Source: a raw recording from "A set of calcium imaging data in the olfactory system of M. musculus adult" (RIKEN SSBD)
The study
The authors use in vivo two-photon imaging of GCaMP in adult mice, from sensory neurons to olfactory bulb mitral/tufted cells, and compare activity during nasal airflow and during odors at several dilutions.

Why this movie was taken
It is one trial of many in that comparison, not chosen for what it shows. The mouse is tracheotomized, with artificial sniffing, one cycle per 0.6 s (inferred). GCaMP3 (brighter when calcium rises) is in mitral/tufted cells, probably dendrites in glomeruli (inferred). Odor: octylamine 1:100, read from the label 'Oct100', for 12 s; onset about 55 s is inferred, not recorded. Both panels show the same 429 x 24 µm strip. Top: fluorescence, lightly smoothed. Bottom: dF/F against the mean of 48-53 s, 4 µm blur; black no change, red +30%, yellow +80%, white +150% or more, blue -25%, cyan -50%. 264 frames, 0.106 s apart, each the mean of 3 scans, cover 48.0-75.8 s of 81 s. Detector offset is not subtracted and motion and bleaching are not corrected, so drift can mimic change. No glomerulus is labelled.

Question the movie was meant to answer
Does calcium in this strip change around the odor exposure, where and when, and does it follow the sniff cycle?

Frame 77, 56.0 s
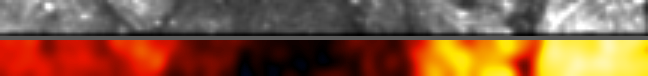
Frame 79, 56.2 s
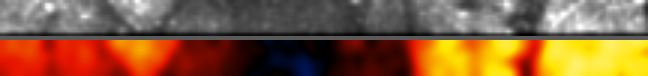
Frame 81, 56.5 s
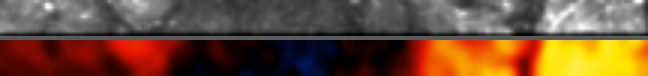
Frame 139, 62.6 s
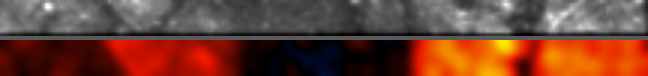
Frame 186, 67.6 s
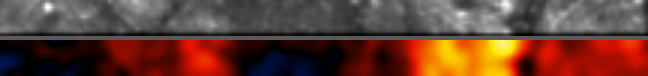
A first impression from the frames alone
Sniff coupling of one group shifts from in phase to nearly antiphase during the exposure. Seen: at 59.1 s the group is bright together with the wedge and the other driven territories. Later it is relatively bright when the others are in their trough (63.0 and 65.4 s) and dim when they peak (63.9 and 67.0 s). The notes measure its late peaks about 0.25 s ahead of the others in a 0.60 s cycle, after a stage of little rhythm near 62.6 s. Inference: slow excitation and sniff-paced inhibition may have different adaptation, so net drive passes through a null and reverses phase. Time within the sniff would then be changed by adaptation, which matters if downstream cortex reads phase. Contamination by neighbouring signal subtracting or adding is a weaker alternative, because the sign differs.

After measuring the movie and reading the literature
A brain patch flips its sniff rhythm mid-odor
In the smell centre of one mouse's brain, one spot about 40 µm wide that normally brightens in step with its neighbours at each sniff lost its rhythm about five seconds into an odor, then brightened nearly half a sniff out of step and stayed so until the movie ended eight seconds after the odor, in four of four recordings.

What cannot be settled here: the cause. No inhibition block, sensory-input, glutamate or voltage data exist, axial motion and residual odor were not measured, and everything comes from one patch, one odor, apparently one mouse.

Mitral and tufted cells follow the sniff even in clean air, and when in the sniff a glomerulus is active is thought to inform about odor. A steady odor might be expected to set that moment once. In this patch it reverses during the exposure.

Seen: in clean air and in the first sniffs of octylamine the patch brightens with the left territory. Calcium then climbs slowly while the sniff rhythm shrinks to a minimum at 59.4-61.0 s, indistinguishable from zero in 3 of 4 trials. The rhythm returns with the opposite sign, leading by 0.23-0.26 s of a 0.60 s cycle. In non-overlapping windows over four trials, antiphase counts are 0/28 before the minimum and 12/12 late in the odor, against 0/12 in each of five other territories. Of 50 tiles rhythmic in all trials, the five that reverse in 4/4 are contiguous and span 40 µm. The reader's observation is confirmed, except that the minimum is about 2 s earlier.

Also seen: at offset the patch rebounds to its largest response and stays antiphase in 20/20 windows up to the end of the movie. A neighbouring responder is antiphase in only 13/20 of those windows, so I do not generalise.

Could processing have made it? Frames average three scans, about 5.7 frames per sniff, equally throughout, and territories in the same frames keep their phase; averaging, smoothing, gamma and an unsubtracted offset cannot invert one patch. The excerpt ends at 75.8 s, so recovery is not seen. In-plane motion, neighbour signal and calcium level do not explain it.

Inferred: two opposing sniff-paced drives whose balance changes would pass near zero and reverse. That part of the reader's inference is supported; bulbar inhibition as the opposing drive is untested. Against a simple two-drive account, the axis is 10-27 degrees off exact antiphase and the phase moves slightly after offset. Altered sensory input, or depolarisation past a combined reversal potential (PMC3432043), remain possible.

Nearest opened paper: PMC13066794, with rebound and seconds-long inverted OFF responses in mouse glomerular dendrites. The offset rebound is therefore of a known kind. What is left as new is a sign reversal of sniff coupling within constant odor that persists afterwards. The probable source, Iwata et al. 2017, could not be read and may plot it.

Deciding tests: sensory-terminal or glutamate imaging of this patch, local GABA block, an odor sensor, and longer clean air.

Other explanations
1. Neighbouring signal or neuropil (about 3%). Against: neighbours are in phase and cannot add an antiphase signal; amplitude peaks in the core (0.10-0.12 against 0.02-0.03 at the edges); subtracting 0, 0.3, 0.5 or 0.7 of the neighbours leaves late lag at -0.24 to -0.27 s in 4/4 trials.

2. Sniff-locked motion (about 3%). Against: in-plane sniff-locked motion is 0.06 px or less (it is largest, 0.060 px, in the late window of the main movie, 0.016 px in air, but does not rise so in the other trials); regressing motion out leaves phase and amplitude; left/right halves and top/bottom halves agree in 4/4. Axial motion is not measurable in these files and could not be tested.

3. Indicator saturation or calcium level (about 4%). Against: at matched mean dF/F the sign is opposite (other4: 0.13 early in phase, 0.13 at 72.5-75.8 s antiphase; other3: 0.13 and 0.07). Saturation shrinks a rhythm but does not invert it.

4. Depolarisation past the combined synaptic reversal potential (about 15%), from the model in PMC3432043. For: the minimum coincides with the peak of the slow calcium rise (59.7-61.0 s). Against: inversion persists when calcium has fallen; voltage not measured.

5. Sensory-neuron block or adaptation, with residual odor (included in the best explanation, about 30 points). For: rebound at offset. Against: the first sniffs are in phase, and left, right and wedge are back to baseline or below after the odor (-0.10 to +0.02) while the patch stays antiphase; those territories may simply be less sensitive.

6. Sniff clock change (under 1%): L phase is fixed.

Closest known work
Nearest: PMC13066794 (opened, passages). Mouse mitral/tufted glomerular dendrites have OFF responses lasting seconds, anticorrelated with ON responses, and rebound excitation. Same: rebound and persistent after-state, so the offset rebound seen here is a known kind. Left as new: the sign of coupling to each sniff reverses, it does so during constant odor, and it persists to clean-air sniffs.

PMC3432043 (opened, passages): rat mitral/tufted membrane oscillations locked to breathing can be silent, positive or negative with excitability; a model has a null near the combined reversal potential. Differs: imposed states, not a reversal seconds into an odor.

PMC7378796 (opened, passages): odor-evoked phase advance in putative mitral cells; no time course of reversal in the passages read.

PMC8059884 (opened, passages): glutamate drive adapts, facilitates or is biphasic over inhalations, and suppression is mostly inherited from input; amplitude, 2-4 s exposures.

PMC4672005 (opened, passages): mitral/tufted temporal profiles change with adaptation over sniffs; no reversal in the passages read.

PMC6597857, PMC3027679, PMC7335155 (opened, passages): background. PMC12236928 (opened, words not matched). PMC4585128, PMC8474650 (not opened; abstract openings): amplitude adaptation.

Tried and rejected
Slow phase drift (minimum and nearly fixed axis). Clock change. In-plane motion. Neighbour subtraction at four strengths. Calcium-level effects. Whole-field effect. Overlapping windows inflating counts: replaced by non-overlapping windows, same result. Generalising to the px 420-512 territory: narrowed, only 13/20 windows after the odor. First registration script failed, replaced by a check. Ten literature searches gave no report of a reversal during exposure.

